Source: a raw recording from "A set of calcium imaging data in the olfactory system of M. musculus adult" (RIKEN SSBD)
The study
In vivo two-photon GCaMP imaging (Olympus FV1000) of sensory neurons, their axon terminals in glomeruli, and mitral/tufted cells. The collection was made to compare activity during nasal airflow (natural breathing, artificial sniffing or continuous flow) and during odors at several dilutions.

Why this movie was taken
It is one trial of a series with octylamine 1:100, under continuous airflow instead of sniff pulses; companion trials used one artificial sniff per 0.6 s. Odor, dilution and airflow are inferred from file labels, and the odor itself may be pulsed. The imaged structures are inferred to be mitral/tufted cell dendrites in glomeruli; the GCaMP variant is not recorded. Both panels show the same 509 x 24 µm strip (0.66 µm per pixel, enlarged 3x). Top: fluorescence in gray, lightly smoothed. Bottom: dF/F against the mean of 47-52 s, 4 µm blur: black no change, red +30%, yellow +80%, white +150% or more, blue -25%, cyan -50%. 207 frames, 0.106 s apart, each the mean of 3 scans, cover 47.0-68.8 s of a 76 s recording. Stimulus times are not recorded; odor onset near 54 s is only inferred from sampled trials of the series. There is no motion or bleaching correction. The trial was not chosen for its content and may be uneventful.

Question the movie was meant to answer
Does fluorescence along the strip change around the odor period under continuous airflow, and if so where, when and in which direction?

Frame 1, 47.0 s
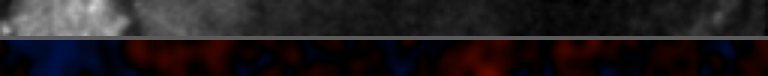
The strip probably crosses several glomeruli of the olfactory bulb, the neuropil balls where axons of sensory neurons sharing one odorant receptor excite the apical tufts of mitral and tufted cells. Spikes and synaptic input let calcium into those dendrites, and GCaMP brightens as it binds calcium. Periglomerular and other local interneurons inhibit the same tufts, so an odor can raise calcium in one glomerulus and lower it in its neighbour. Sniffing normally delivers odor in pulses, and sensory neurons also respond to airflow itself; continuous flow removes that rhythm, so this trial asks what octylamine does without sniff-locked drive.

At 47.0 s, about 7 s before the inferred odor onset, the dendrites appear to be at rest under airflow. One end of the strip holds a strongly fluorescent, sharply bounded tuft, probably one glomerulus; a dimmer region adjoins it, and the rest is faint apart from small bright processes near the far end. Brightness here mixes resting calcium with GCaMP expression and focus, so it does not rank activity. The bright tuft sits slightly below its own baseline mean and its neighbour slightly above, which could be ongoing spontaneous activity. In the faint stretches, similar patches are probably mostly photon noise over low baseline fluorescence.

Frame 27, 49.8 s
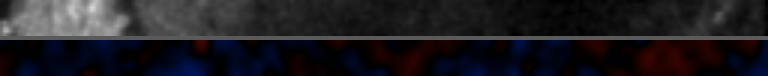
The dendrites stay at baseline before the inferred odor onset, with small fluctuations but no sustained calcium change. The bright tuft swings between about -7% and +6%: low at 47.4-47.5 s, above its mean by 48.4 s, low again at 48.8 s and nearly back by 49.8 s. The dimmer neighbour dips by about 7% at 47.4 s, rises by 6-9% around 48.0 s, then returns to within a few percent of zero.

That rise fills the neighbour and stops at the border with the bright tuft, which is slightly low at the same moment. Photon noise would not respect that border, so this supports two separate glomeruli, each with its own shared input. Spontaneous firing, for example external tufted cell bursts synchronised within a glomerulus, could cause this, but slight focus shifts could contribute. The faint stretches still show only shifting, noise-like patches. A convincing odor response must outlast or exceed these swings.

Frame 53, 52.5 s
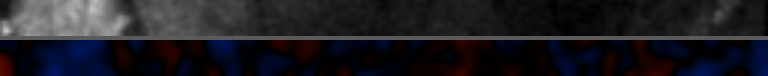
The glomeruli remain in their resting regime, still before the inferred odor onset, with brief swings but no sustained calcium change. The dimmer glomerulus rises by about 4-5% across most of its width at 51.1-51.2 s, falls just below its mean by 51.6 s, dips to about -8% at 52.1 s and is around zero at 52.5 s. The bright tuft is just as variable, ranging from about -9% to +6%, whereas the faint stretches stay within a few percent.

The bright tuft is slightly low when its neighbour rises at 51.1 s and near or slightly above its mean when the neighbour dips at 52.1 s. This again favours separate inputs: the two fluctuate independently, with no consistent opposition, so nothing here shows that one glomerulus inhibits the other. Because the baseline mean includes any ongoing firing, a dip could be a pause between spontaneous bursts, or local inhibition. The tuft's outline stays put, arguing against sideways movement, but a small focus shift could still contribute. The bright tuft's dip near 52.3-52.5 s resembles its earlier ones, so it is not evidence of an odor response.

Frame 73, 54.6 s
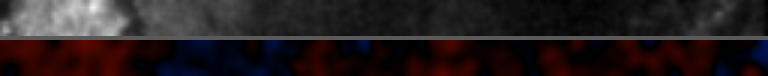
The dendrites cross the inferred odor onset near 54 s without a sustained calcium change, so any octylamine drive has not yet separated from the resting swings. The bright tuft goes from slightly low to about +6% by 53.2 s, reaches about +10% at 53.9 s, its largest rise so far, falls to about -8% by 54.4 s and is near +7% at 54.6 s.

An odor response should exceed the earlier swings, and this one barely does, then reverses within about 0.5 s. The whole tuft brightens and dims together while its neighbour stays within a few percent of zero, and across the pre-odor period the two fluctuate independently. That suits brief firing synchronised within one glomerulus, for example external tufted cell bursts. A breathing-related focus change affecting mainly the bright tuft cannot be excluded, but neither the neighbour nor the far end mirrors its swings, so a tilt of the tissue has little support.

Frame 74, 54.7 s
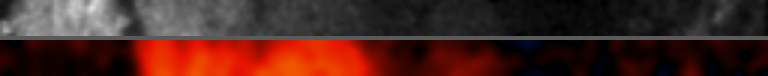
The dendrites next to the bright tuft fire abruptly: calcium goes from baseline to about +35% on average within one 0.1 s frame, some four times the largest earlier swing there. Octylamine probably now drives the sensory axons. Their glutamate would depolarise the tufts, with external tufted cells amplifying and synchronising the burst, and calcium would enter through voltage-gated channels and NMDA receptors.

The rise stops sharply at the border with the bright tuft, which stays near baseline. A focus shift should have disturbed that tuft too, so this is hard to explain by movement and adds to the case for separate inputs. The active stretch spans about 155 µm and has two stronger zones. Mouse glomeruli have a median effective diameter near 78 µm [PMC12686850], so what I called one neighbour is probably two abutting glomeruli, which start together at about the same strength. A weaker rise beyond it, near +11%, could be a third territory starting slightly later, sparser dendrites or out-of-focus light.

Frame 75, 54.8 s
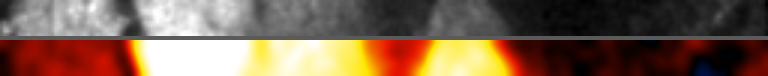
The dendrites now surge together in at least three glomerular territories, which makes odor arrival much more likely than a spontaneous burst in one glomerulus. The stretch next to the bright tuft splits at a sharp internal step: the nearer half climbs past +150%, the farther half to about +125%, supporting two abutting glomeruli of roughly 75-80 µm each. Past a gap at only about +30%, a wedge-shaped territory reaches about +115%. Its slanted borders, visible in raw fluorescence too, suggest the strip cuts a rounded glomerulus off centre. It is better explained as a third glomerulus, recruited slightly later, than as sparse dendrites or stray light. Unsubtracted detector offset understates the change in dim territories, so the percentages do not rank how strongly each is driven.

Glomeruli with probably different receptors firing within about 0.1 s point to a shared trigger, presumably octylamine reaching the epithelium, with glutamate release and dendritic amplification steepening the rise. The bright tuft has gained about 20%, twice its largest resting swing, so it is probably beginning to join, behind its neighbours.

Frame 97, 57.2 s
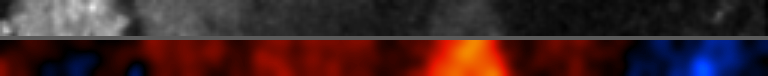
The dendrites answer the presumed octylamine in a train of synchronised bursts that separate out of a larger, longer first response. The bright tuft is clearly recruited: it climbs to about +80% at 55.1 s, roughly 0.1 s behind its neighbours, then peaks at about +35 to +45% in each later burst and returns to baseline between them. The nearer glomerulus stays above +100% until the second burst, while the farther one falls to about +15%. New bursts start at about 55.4, 56.1 and 56.7 s and reach above +100% in all three strongly driven glomeruli. The nearer glomerulus's troughs fall from about +100% to +36%, +19% and +11%, perhaps as sensory axons adapt or inhibition builds up.

The roughly 0.6 s spacing is regular, and the dendrites showed no such rhythm before the odor, so pulsed odor could pace the axons; external tufted cell bursting cut short by inhibition is an alternative. By 57.2 s only the wedge stays clearly raised, near +45%. Its calcium peaks late and clears late in every cycle, so this is a lag rather than a separate wave.

At the far end an oblique process fades from 55.3 s to about -17%, and its surroundings more weakly. It dims where it lies while the bright spot beside it keeps its place, and the companion trials repeat the loss, so odor-evoked suppression is more likely than displacement.

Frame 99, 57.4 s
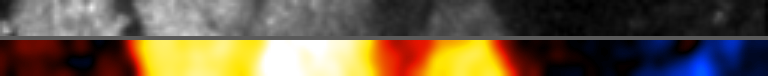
The glomeruli fire another strong synchronised burst, their fifth, with the farther of the two abutting glomeruli in front. It reaches about +75% at 57.3 s, while the nearer one is only near +20% and the wedge-shaped one is still falling from its previous burst. One frame later all three are high: the farther at about +140%, the nearer about +100% and the wedge about +85%.

The pair began almost together in the first response, but the farther one has led by a few hundredths of a second in the bursts since. Its sensory axons may be recruited earlier in each cycle, or its tufts may reach threshold or escape inhibition sooner. Bursts starting near 54.8, 55.4, 56.1, 56.7 and 57.3 s recur every 0.6 s or so. Such regularity across several glomeruli suits a shared pace-maker such as pulsed odor, although a synchronised local oscillator remains possible.

The bright tuft dips to about -9% at 57.3 s and is only at +6% one frame later; being the last to rise in each earlier burst, it may simply be due next. The far-end process stays near -17% throughout, which fits sustained suppression better than a focus shift tied to each burst.

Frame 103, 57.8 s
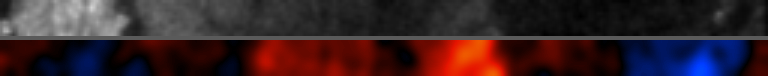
The driven glomeruli finish this burst in sequence, and the bright tuft joins late, as it has in each burst. The farther abutting glomerulus is already falling at 57.5 s, its neighbour holds near +100%, and the wedge-shaped one peaks at about +135%. The tuft jumps from +6% to about +35%, holds one more frame, then returns to or slightly below baseline by 57.8 s. Its lag of about 0.12 s behind the farther glomerulus could come from slower sensory input, weaker drive or recruitment through the local circuit. In other recordings, juxtaglomerular cells start at glomerulus-specific latencies spread over about 150 ms, probably set by their sensory input [PMC6397951].

The abutting pair drops from about +100% to below +30% within 0.2 s, so firing probably stops abruptly, through periglomerular inhibition or a break in odor drive; calcium clearance and GCaMP unbinding would stretch the fall. The nearer one reaches baseline, while the wedge keeps about +35%. A faint territory beyond the wedge peaks only now, near +10% at 57.7 s, as the others fall; it repeats in the companions, so it is probably a weak, delayed response rather than noise. The far-end process stays near -18% through rise and collapse alike, again arguing against a burst-locked focus shift.

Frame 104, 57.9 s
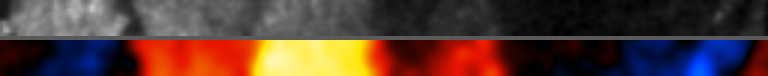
The two abutting glomeruli reignite about 0.6 s after the last burst began, so firing in their dendrites had been interrupted rather than exhausted. Within one frame the farther one jumps from about +15% to above +100%, while the nearer climbs from near baseline to about +35%. The sharp step between them persists. The wedge-shaped glomerulus instead keeps falling, to about +27%, and the bright tuft stays slightly low, so a general brightness or focus change cannot explain the rise.

This repeats the order at 57.3 s: the farther glomerulus leads, its neighbour lags and the wedge is still declining. The farther one's tufts may receive earlier or stronger renewed sensory drive, or escape inhibition first; the wedge, which peaked later, is still clearing calcium or still suppressed. The interval matches every earlier one, so the bursts keep time rather than restarting whenever local inhibition happens to lift. That fits input paced by pulsed odor, though an entrained or intrinsic oscillator could look the same. The far-end process stays near -19%, again largely indifferent to burst timing.

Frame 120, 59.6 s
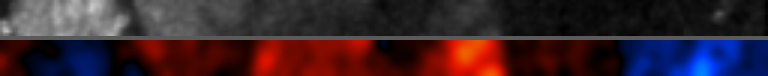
The glomeruli hold a steady shared rhythm, with calcium peaking together near 58.0, 58.6 and 59.2 s and collapsing between. The order is kept in each burst: the farther abutting glomerulus first, its neighbour about 0.05 s later, the wedge-shaped one about 0.1 s later and the bright tuft last. All three strongly driven glomeruli pass +100% every time, with little change in strength. Each trough returns the nearer glomerulus almost to baseline, while the wedge keeps about +25 to +30%, so its firing or calcium clearance probably ends more slowly. The bright tuft joins each burst at about +35% and dips to about -6 to -11% between them, as if each burst were followed by brief inhibition or a pause in spontaneous firing.

The roughly 0.6 s spacing matches the companion trials' sniff interval. In those trials the farther glomerulus pulses at this rate before the odor too, whereas here it was flat, so residual airflow modulation has little support. Pulsed odor pacing the sensory axons is the likeliest source, with inhibition sharpening each burst; mitral and tufted cells can follow odor pulses well above this rate [PMC9145232]. Intrinsic bursting synchronised across glomeruli remains possible. The far-end process stays near -16 to -23% throughout.

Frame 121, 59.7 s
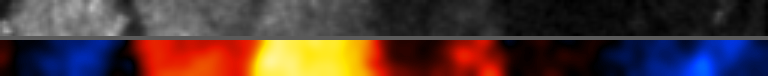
The farther abutting glomerulus fires first again, its dendrites jumping from about +17% to about +95% in one frame while its neighbour climbs from near baseline to about +32%. The neighbour's calcium is slightly lower just short of their shared border than deeper inside, so its rise is its own activity rather than light spilling across. The wedge-shaped glomerulus is still falling, to about +20%, and the bright tuft is near -10%.

This repeats the order at 57.3 and 57.9 s, and the farther glomerulus has led every burst since the near-simultaneous first one. Earlier or stronger sensory drive could bring its tufts to threshold sooner in each cycle, or they may escape inhibition earlier; the wedge's decline may be leftover calcium or lingering inhibition.

This ninth onset falls about 0.6 s after the eighth, like all those before it. The timing favours a common paced input, while the fixed order is set within or upstream of each glomerulus. The far-end process stays near -21%, and its surroundings have sunk to about -10%.

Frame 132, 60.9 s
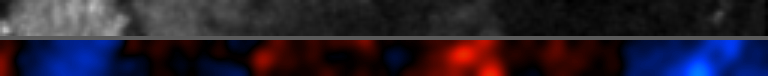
The glomeruli complete two more bursts in the same sequence, then fall almost silent. The farther abutting glomerulus leads again at 60.3-60.4 s, above +100% while its neighbour is near +65% and the wedge-shaped one about +32%. A frame later all three reach roughly +105 to +130%, and the bright tuft joins at about +30%, as it did at 59.9 s. This is the tenth burst, and all ten onsets fall about 0.61 s apart. That regularity favours paced sensory input, most likely pulsed odor, because these dendrites showed no such rhythm under airflow alone before the odor; a synchronised local oscillator remains possible.

At 60.9 s the abutting pair lies near baseline, the farther one's lowest level since the response began. The next burst would be due about now, so drive may be failing or merely one frame late. The wedge keeps about +20%, and the tuft dips to about -12%. The far-end process stays near -21% even in this lull, so its decrease does not need renewal by each burst; tonic inhibition or loss of its own excitatory input could hold it down.

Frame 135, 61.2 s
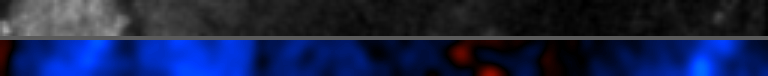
The driven glomeruli miss the burst due near 60.9 s and their dendrites fall silent, so drive has failed rather than run a frame late. The octylamine pulses have probably ended, although residual inhibition could also block a cycle.

The nearer abutting glomerulus sinks from baseline to about -22% within 0.3 s, stepping at its border with the farther one, which reaches about -10%. That glomerulus-bound border and speed argue against bleaching, and a focus shift is unlikely to respect it. Its baseline mean probably includes spontaneous firing, which would fit its variability before the odor; periglomerular inhibition or afterhyperpolarization may now silence it, letting calcium fall below rest. The farther glomerulus is dimmer, so unsubtracted detector offset makes its drop look smaller, and it may be silenced as well.

The bright tuft also deepens to about -20%. The wedge-shaped glomerulus fades from about +20% to near its mean, with small residual spots, the slowest to clear. The far-end process is near -23%, so its decrease is not specific to the silence.

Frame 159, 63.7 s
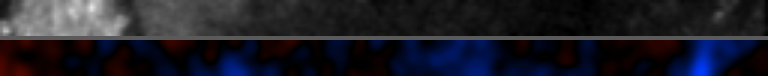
The nearer abutting glomerulus goes through a deep post-response silence and then regains its resting calcium. Its dendrites sink to about -28% by 62.0 s, ease to about -15% by 62.9-63.3 s and are near baseline by 63.7 s, with no burst evident. This reversal within its own borders argues against bleaching and supports a lull in spontaneous firing; the same drop follows the odor in the companion trials. Lingering periglomerular inhibition, afterhyperpolarization or sensory axons still adapted after the odor could each cause it, the last by removing airflow-evoked input.

The bright tuft recovers sooner, by about 62.5 s, and then only fluctuates. The farther glomerulus dips to about -13% at 61.6 s and returns, while the wedge-shaped one, last to clear, reaches about -11% and is still near -9%, perhaps a weaker, later suppression.

Most of the far end also returns to baseline, leaving the oblique process near -13%. It recovers gradually where it lies, without shifting relative to the bright spot beside it, so slow release from odor-evoked suppression fits better than displacement.

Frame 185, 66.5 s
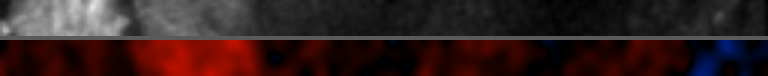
The nearer abutting glomerulus moves from silence to activity above its pre-odor level. Its dendrites rise to about +10% by 64.2 s, reach +19% at 65.1 s, ease to about +5% by 66.1 s and regain about +20% by 66.5-66.6 s. Both peaks are about twice the largest pre-odor swing, though far short of the odor bursts, and end sharply at the border with the farther glomerulus, which rises only a few percent. Staying above the mean for over 2 s suggests mild rebound excitability or stronger airflow-evoked input as inhibition or adaptation lifts. The companion trials also show a rise after the silence, so this is probably a stimulus aftereffect rather than chance firing.

The bright tuft dips slightly at 64.1 and 65.1 s as its neighbour rises, but both are up at 66.5 s, so direct mutual inhibition remains unproven.

The wedge-shaped glomerulus also loses its mild suppression, turning positive, about +6 to +9%, by 66.0-66.5 s. Faint rises of similar size along parts of the far end could reflect slow recovery or a small focus shift. The far-end process returns almost to its mean by 66.0 s, completing most of its recovery about 5 s after the last burst.

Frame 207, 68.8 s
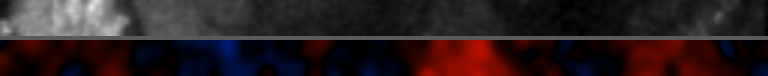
The wedge-shaped glomerulus takes over as the most raised territory, while the nearer abutting one returns to rest. The wedge's dendrites climb from weakly positive to about +17% by 66.9 s and stay near +10 to +19% to 68.8 s, filling the same slanted outline as during the odor bursts. Without deep troughs, this looks more like renewed, unsynchronised firing, perhaps rebound or airflow-evoked input, than another odor response. The companion trials show a late rise in the wedge at the same stage, which favours a slow aftereffect of the odor over chance focus drift, though drift could still add to it. The far end is also slightly raised, by several percent, so its suppression has ended.

The nearer glomerulus fades to about +5% by 67.6 s, rises to about +12% at 68.4-68.5 s and falls just below its mean at 68.8 s, so its rebound was not a lasting elevation. The bright tuft only fluctuates.

The trial thus shows ten large, glomerulus-specific bursts about 0.61 s apart from 54.7 s, the last peaking near 60.5 s, then suppression for about 3 s and a modest, glomerulus-specific rebound.

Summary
The strip probably crosses olfactory bulb glomeruli, where sensory axons excite mitral/tufted cell tufts and local interneurons inhibit them; GCaMP reports the resulting dendritic calcium. From 47.0 to 54.6 s the dendrites showed only small swings, within about 10% of baseline. At 54.7 s the two abutting glomeruli beside the bright tuft rose abruptly, and by 54.8 s a wedge-shaped third had joined. Ten synchronised bursts followed, about 0.61 s apart, the last peaking near 60.5 s; the three glomeruli passed +100% in each. The first response was the longest. From the second burst the farther abutting glomerulus led, its neighbour followed by about 0.05 s, the wedge by 0.1 s and the bright tuft by 0.12 s. The tuft reached about +80% in the first burst and +35 to +45% later. Pulsed odor most likely paced the sensory axons, with local circuits sharpening each burst; intrinsic bursting remains possible. The burst due near 60.9 s failed. The nearer glomerulus then sank to about -28% by 62.0 s, recovered by 63.7 s and rose to about +20% at 65.1 and 66.5 s. The wedge ended mildly raised, near +17%, at 68.8 s.

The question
Yes, fluorescence changes, although stimulus times and a no-odor control are missing. Large increases begin at 54.7-54.8 s, close to the inferred onset, and recur until about 60.5 s. They fill the two abutting glomeruli, the wedge and, later and more weakly in percentage terms, the bright tuft; a faint territory beyond the wedge rises by about 10%, some 0.27 s behind the leader. Decreases occur too: an oblique process at the far end fades to about -20% during the bursts (57.8, 60.9 s), its surroundings to about -10%, and the nearer glomerulus falls below baseline afterwards (61.2-62.0 s). Sharp borders make movement a poor explanation for the increases, and the far-end process fades without shifting. A second continuous-airflow trial repeats all this. The two sniff-pulsed companions also give ten bursts at this period in the same order, but their farther glomerulus already pulses every 0.6 s before the odor and fires large pulses after it. Continuous airflow thus removes the rhythm around the odor, not during it. Percentages understate dim territories and do not rank glomeruli.

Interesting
First, the farther abutting glomerulus led its neighbour in every burst after the first (57.3, 57.9, 59.7, 60.3 s), while the wedge was still falling. This could reflect earlier or stronger sensory drive or faster escape from inhibition. I am confident of the order, which the companions share, but not its cause. Faster imaging across concentrations, with sensory terminals imaged in a second colour, could separate these.

Second, the nearer glomerulus fell well below its pre-odor mean, recovered and then exceeded its pre-odor swings. This suggests interrupted firing, through inhibition, afterhyperpolarization or sensory adaptation, followed by mild rebound. All three companion trials show the drop and a later rise, so I am fairly confident of the event but not the mechanism. Local GABA receptor block and terminal imaging would test it.

Third, the far-end process stayed low through bursts and troughs, recovered almost fully by 66.0 s and was slightly raised at 68.8 s. It faded in place and did so in every companion trial, so odor-evoked suppression is more likely than displacement; whether lateral inhibition or lost excitation causes it is unknown. A calcium-insensitive marker, blank-air trials and GABA receptor block would help decide.

